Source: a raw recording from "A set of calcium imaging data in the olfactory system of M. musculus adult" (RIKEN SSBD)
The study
Two-photon GCaMP imaging in living adult mice of olfactory sensory neurons and of mitral/tufted cell dendrites in olfactory bulb glomeruli, under controlled nasal airflow. Series vary airflow rate, odor, dilution, and periodic versus continuous airflow.

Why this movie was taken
It is one trial of many, not chosen for what it shows. Filmed are mitral/tufted dendrites in glomeruli (inferred); GCaMP variant not recorded. Odor: guaiacol 1:1000, with one artificial sniff per 0.6 s (both inferred). Odor onset, about 54 s, is inferred from signals in sampled trials of the series; offset is not given. Both panels show the same 509 x 24 µm strip, 0.66 µm per pixel before 3x enlargement. Top: fluorescence. Bottom: dF/F against the 47-52 s mean: black no change, red +30%, yellow +80%, white +150% or more, blue -25%, cyan -50%. Frames are 0.106 s apart, each the mean of 3 scans, covering 47.0-68.8 s of a 76 s recording. Blurring limits fine detail, strong responses can clip, and motion and bleaching are uncorrected.

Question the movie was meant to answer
Does fluorescence along the strip change around odor presentation under periodic airflow, and if so where, when and in which direction?

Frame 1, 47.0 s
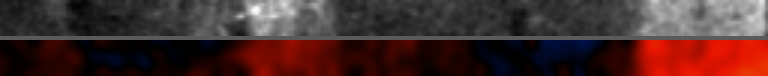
The strip crosses several olfactory bulb glomeruli, neuropil balls in which axons of sensory neurons sharing one odorant receptor release glutamate onto the apical dendritic tufts of mitral and tufted cells. The GCaMP here is inferred to sit in those tufts, so brightness reports their calcium, raised by synaptic input and by spikes that travel back from the soma. Periglomerular and other interneurons shape this signal through inhibition. In other work, artificial sniffs of plain air drive sensory axons in about half of all glomeruli (reviewed in PMC13116878), so each sniff can activate some glomeruli without odor. The trial asks what guaiacol adds to, or takes from, that airflow rhythm.

Odor is not due for about 7 s, yet the tufts are not uniformly at rest. A bright glomerulus cut off by one end of the strip, with about 90 µm in view, stands roughly 30% above its own 47-52 s mean across its whole visible width, and a second bright one near the middle is raised by about 15%. The neuropil between them sits near baseline. Such sharply bounded elevation suggests glomerulus-specific activity, probably a sniff-driven calcium peak, although one frame cannot separate this from spontaneous bursting or slow drift.

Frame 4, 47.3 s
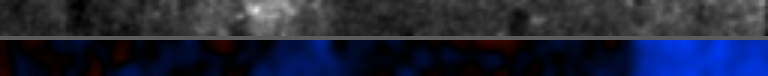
The end glomerulus is emptying its dendritic calcium, falling from about 30% above its mean to roughly 20% below it within 0.3 s, half of the inferred 0.6 s sniff cycle. Its whole visible width falls together behind a fixed edge, as expected if the tufts share one sensory input that has just lapsed. Calcium is then probably pumped out and buffered, perhaps helped by periglomerular inhibition. So fast a fall makes slow drift, left open earlier, or bleaching unlikely. Dropping below the mean need not be active suppression, because that mean averages peaks and troughs.

The middle glomerulus runs slightly later: it climbs a little more at 47.1 s while its neighbour is already falling, then dips modestly below its mean by 47.3 s. Neuropil between them brightens only faintly before settling near baseline. The lag hints at glomerulus-specific sniff phase, known from other work, but further cycles must confirm it.

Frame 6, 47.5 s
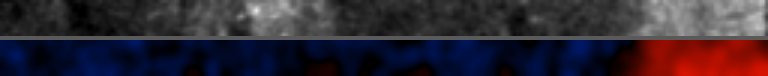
The end glomerulus refills with dendritic calcium far faster than it emptied. It bottoms out at 47.4 s, slightly deeper than before, then swings from roughly a quarter below its mean to about 20% above it by 47.5 s. A rise this large within one 0.1 s frame, after a fall spread over several, fits a synchronous volley from sensory axons sharing one receptor, followed by slower calcium clearance and GCaMP decay. The tufts brighten together and stop at the same border. High calcium at 47.0 s and again at 47.5 s is compatible with the inferred 0.6 s sniff, so airflow drive now looks more likely than spontaneous bursting, though one repeat is thin evidence.

The middle glomerulus also reaches its trough at 47.4 s, nearly 20% down, but by 47.5 s has only recovered to about its mean. This supports its later rise, from slower or weaker input. The rest of the strip dims by 5-10% at 47.4 s, so part of that trough may be shared background, out-of-focus light or axial movement; the tissue does not visibly shift sideways. No odor is due yet.

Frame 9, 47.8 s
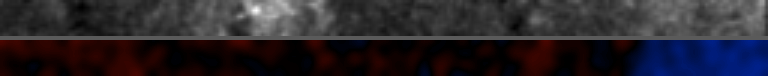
The end glomerulus completes a second calcium pulse. Its tufts keep filling to nearly 30% above the mean at 47.6 s, so the rise spans two steps, the first much larger. They then drop to about 10% above by 47.7 s and 10% below by 47.8 s, again together behind a fixed border. Peaks about 0.6 s apart match the inferred sniff, strengthening the case for airflow drive without odor.

The middle glomerulus repeats its lag. It jumps to nearly 20% above its mean at 47.6 s, one frame after its neighbour's jump, and stays about 15% up at 47.7 s while the neighbour empties, returning near the mean by 47.8 s. A lag seen twice favours glomerulus-specific timing, probably from differing sensory input or local inhibition, and shared tissue motion alone would not easily offset the two. The surrounding neuropil shifts only faintly, from just below its mean to just above.

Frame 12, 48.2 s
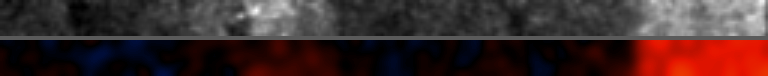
The end glomerulus starts a third calcium pulse on the same rhythm. Its tufts bottom out about 25% below their mean at 48.0 s, roughly 0.6 s after the previous trough, recover partway at 48.1 s, then jump to about 30% above it by 48.2 s. Slow emptying followed by abrupt refilling again fits a synchronous sensory volley, so entrainment by the inferred sniff is now well supported, still without odor.

The middle glomerulus keeps its lag: its dendrites are still losing calcium at 48.1 s, reaching about 20% below the mean while the end glomerulus is already refilling, and return only to slightly above the mean by 48.2 s. This third offset strengthens the case for glomerulus-specific timing.

The surrounding neuropil also dips, by 5-10%, at 48.0-48.1 s and recovers with the middle glomerulus. Weak activity in dendrites there, out-of-focus signal or axial movement could explain this, so part of the middle trough may be shared.

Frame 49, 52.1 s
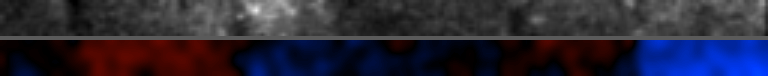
The system holds the same pre-odor state: airflow-locked dendritic calcium cycles with no lasting change in level. The end glomerulus still jumps to about 25% above its mean (51.2 and 51.8 s) and empties to about 25% below it (51.0 and 51.6 s), keeping the 0.60 s rhythm. Such repeatability suggests steady sensory drive without marked adaptation.

The middle glomerulus peaks only 0.04-0.09 s after the end one in every cycle. Frames 0.1 s apart catch that lag unevenly, so it can look absent, as at 51.2 s, though it is steady.

A third timing now stands out. Dendrites on the far side of the middle glomerulus stay below their mean at 51.8 s while the end glomerulus peaks, rise at 52.0 s, and remain about 10% up at 52.1 s after the middle glomerulus has fallen. Their sharp border with it suggests a separate, weakly driven glomerulus, perhaps with later input or slower calcium clearance. Nearly the whole strip dips by 4-11% near 51.0 and 51.7 s, without a visible sideways shift, so weak airflow drive, shared background or axial movement may contribute to the troughs.

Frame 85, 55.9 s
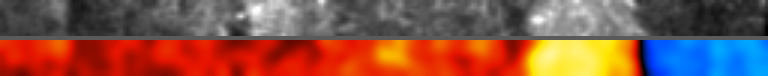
Guaiacol, due about 54 s, has probably reached the epithelium, and neighbouring glomeruli now respond in opposite directions. The airflow rhythm runs on until 54.5 s. Tufts abutting the end glomerulus then reach nearly 100% above their mean at 54.6 s and exceed 150% at 54.7 s, where the display clips. They surge again near 55.4 s, weaken to about 25% by 55.8 s and rebound to roughly 95% at 55.9 s, showing sniff-timed sensory drive. The tissue I called neuropil between the bright glomeruli therefore contains this glomerulus.

The end glomerulus fills once more, to about 35%, then loses its airflow rhythm: calcium drains to about 35% below its mean by 55.8 s, without refilling near 55.3 or 55.9 s. Lateral inhibition through periglomerular or short-axon cells and loss of sensory drive are both possible; in other work, suppressed mitral/tufted calcium nearly always came with reduced glutamate input (PMC8059884). Opposite changes across a fixed border argue against motion or bleaching.

Elsewhere dendrites join in sequence: those at the strip's other end at 54.7 s, then those beside the middle glomerulus, which reach about 75-95% at 55.0 and 55.6 s. The middle glomerulus rises to about 45% at both times, and tissue between it and the strong responder to about 60% by 55.7 s.

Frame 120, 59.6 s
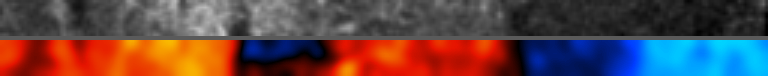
Guaiacol's effect shifts from the strong early responder to other glomeruli. The glomerulus abutting the end one runs down sniff by sniff, peaking at about 130% above its mean at 56.0 s, 80% at 56.6 s and 20% at 57.2 s, then sits roughly 10-15% below the mean from 58.4 to 59.6 s with no clear pulses. So graded a decline fits adaptation of its sensory axons, growing inhibition or depressed glutamate release; strongly adapting glutamate input at higher odor concentration is known from other work (PMC8059884). Odor offset would not easily explain why other glomeruli stay active.

The tufts beside the middle glomerulus sag to sniff peaks near 55% at 56.8 s, then climb to about 75% at 59.3 s. Tissue between the middle glomerulus and the spent responder keeps pulsing between about 30% and 60%, peaking near 58.7 and 59.3 s, roughly 0.2 s later in the sniff cycle than before odor. It outlasts the responder and stops at its border, so out-of-focus signal from it cannot be the main source. Dendrites at the strip's other end pulse to 25-30% about 0.3 s earlier, near 58.4 and 59.1 s, so they form a separate unit.

The middle glomerulus sinks from about 35% to near its mean. The end glomerulus settles about 45% below, without pulses, consistent with sustained inhibition or lost sensory drive.

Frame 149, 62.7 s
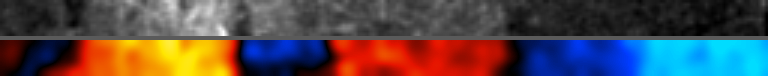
Guaiacol's late response narrows as one unit drops out. Dendrites at the strip's other end pulse to about 25% above their mean until 60.2 s, then miss the next sniff: they are near baseline by 60.7 s and later manage only faint ripples, up to about 10%. Their border with the tufts beside the middle glomerulus lies close to a dark gap in the tissue, so they probably belong to a separate glomerulus. A loss within one sniff suggests its drive fell below threshold or was inhibited; odor offset remains possible.

The tufts beside the middle glomerulus instead strengthen, from about 50-75% to 60-80%, with only modest sniff ripples on a high plateau. Input that facilitates with repeated sniffs, known from other work (PMC8059884), or recurrent excitation could do this.

Tissue between the middle glomerulus and the spent responder still follows the sniff, rising to about 55% near 61.7 and 62.2 s and sagging to about 30% between. The middle glomerulus shows a weaker version at the same times, from about 10% above to 10% below its mean; some may be light from its neighbours. The spent responder and end glomerulus show no clear pulses and sit about 15-20% and 45-47% below, so their suppression persists.

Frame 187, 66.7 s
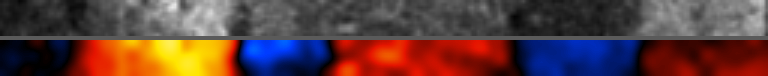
The end glomerulus escapes its odor-period suppression by stages and follows the sniff again. Its tufts lie about 45-47% below their mean without pulses until 63.6 s, when a faint pulse appears; each following sniff fills them further, to about 35% below at 64.3 s, 20% below at 64.9 s, the mean at 65.5 s and 10-15% above at 66.1 and 66.7 s. Troughs near 65.9 and 66.6 s still lie 30-40% below. Sensory drive has probably returned as guaiacol cleared, or inhibition has lifted; a gradual return fits a slowly falling odor or inhibition level. This reversal makes bleaching a minor factor there.

Recovery is not bulb-wide. The tufts beside the middle glomerulus keep their plateau at about 60-85%, so their activity alone cannot be what silenced the end glomerulus; prolonged odor-evoked input is known from other work (PMC8059884). Tissue between the middle glomerulus and the spent responder still ripples, highest near 65.9 and 66.5 s, when the end glomerulus is emptiest. Before odor it peaked only about 0.1 s after the end glomerulus, now about 0.3 s, so its later sniff timing under odor has outlasted the end glomerulus's suppression. The middle glomerulus sinks to 5-20% below its mean with small ripples at that later timing. The spent responder stays 13-19% below its mean, with a ripple of only a few percent.

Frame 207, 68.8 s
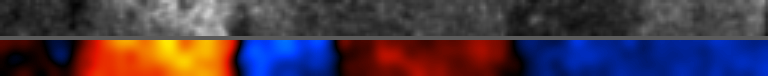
The end glomerulus has regained its airflow-driven calcium cycle. Its tufts empty to about 35% below their mean at 67.7 s, refill to nearly 30% above by 68.0 s, empty again by 68.4 s, then jump to about 25% above in one step at 68.5 s and 30% at 68.6 s. Abrupt filling and slower emptying again fit synchronous sensory volleys followed by calcium clearance, at pre-odor strength.

The middle glomerulus has not recovered: it sinks to about 12-23% below its mean, lower than at 62.7 s. Its pre-odor pulses of nearly 20% either way are reduced to ripples of about 5%, timed with the tissue beside it, so part may be light from there. Persistent local inhibition or weaker sensory input could explain this; bleaching may contribute, but the end glomerulus's full recovery argues against a large effect. The tufts on its other side keep a rippling but declining plateau, roughly 45-75%. Tissue toward the spent responder still peaks near 30% as the end glomerulus empties, but weakens to about 10-13% between peaks, perhaps as odor drive fades.

The spent responder shows a weak ripple, about 7-19% below its mean, in step with the end glomerulus, possibly returning sensory drive or out-of-focus signal from that neighbour.

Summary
Each glomerulus pools sensory axons sharing one odorant receptor onto mitral/tufted tufts, whose calcium GCaMP reports. Before odor (47.0-54.5 s), airflow alone probably drove the end glomerulus: its tufts filled abruptly and emptied more slowly every 0.60 s, from about 25% below to 25-30% above their mean. The middle glomerulus pulsed by nearly 20% either way, 0.04-0.09 s later; the rest of the strip rippled more weakly and later still.

From 54.6 s, guaiacol split the population. The glomerulus abutting the end one exceeded 150%, then its bursts shrank sniff by sniff to about 20% at 57.2 s, and it sat below its mean from about 58 s. The end glomerulus filled once more, lost its pulses and stayed about 45% down until 63.6 s. The tufts beside the middle glomerulus rose from 54.8 s, sagged near 56-57 s, then held a rippling plateau, strongest near 63-65 s. Dendrites at the strip's other end pulsed until 60.2 s and then dropped out. The end glomerulus recovered in steps from 63.7 s and pulsed at pre-odor strength by 68 s, while the middle one, after an early rise to about 45%, ended 12-23% down. Adaptation, lost sensory drive and lateral inhibition are plausible causes, but none was measured.

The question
Yes: fluorescence changes around the expected odor time, in both directions. Increases begin at 54.6-54.8 s: briefly in the glomerulus abutting the end one, until about 60.5 s at the strip's other end, and to 68.8 s in the tufts beside the middle glomerulus. Tissue between the middle glomerulus and the early responder also pulses upward, to 68.8 s. The end glomerulus falls below its mean from about 55 s and recovers stepwise from 63.7 s; the middle one rises first and ends low. Frames at 52.1, 54.6-55.9, 60.2-60.7, 62.7 and 63.7-68.8 s show this best. The movie answers where, when and which direction clearly, but attribution to guaiacol only partly: onset is inferred, offset unknown, and there is no blank trial. Sideways motion is negligible and the end glomerulus's recovery limits bleaching there; axial motion or bleaching may still affect small decreases.

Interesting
1. The end glomerulus, the one most strongly driven by airflow, lost its rhythm during odor and regained it over about seven sniffs, each filling it further than the last. This could be lateral inhibition or reduced sensory input; in other work, suppressed mitral/tufted calcium nearly always came with reduced glutamate input (PMC8059884). I am confident of the loss and recovery, not the cause. Imaging axon terminals and dendrites together, with GABA receptors blocked locally, would separate these.

2. The tufts beside the middle glomerulus respond in two phases: an early peak, a sag near 56-57 s, then a plateau with shallower ripples. Early inhibition followed by facilitating input, recurrent excitation or accumulating calcium is possible. The pattern is clear in this trial; the mechanism is a guess. Repeat trials with recorded odor timing, a glutamate sensor and varied odor duration could test it.

3. Odor shifts sniff timing. Tissue beside the middle glomerulus peaked about 0.1 s after the end glomerulus before odor, but about 0.3 s after it late in the movie, near opposite phase; dendrites at the strip's other end moved slightly earlier during odor. Sensory inputs with glomerulus- and odor-specific latencies are known (PMC8059884); local inhibition could also contribute. I am fairly sure of the larger shift, less of the smaller, given frame spacing. Faster imaging aligned to recorded airflow, at several sniff rates, would test whether delay or phase is fixed.

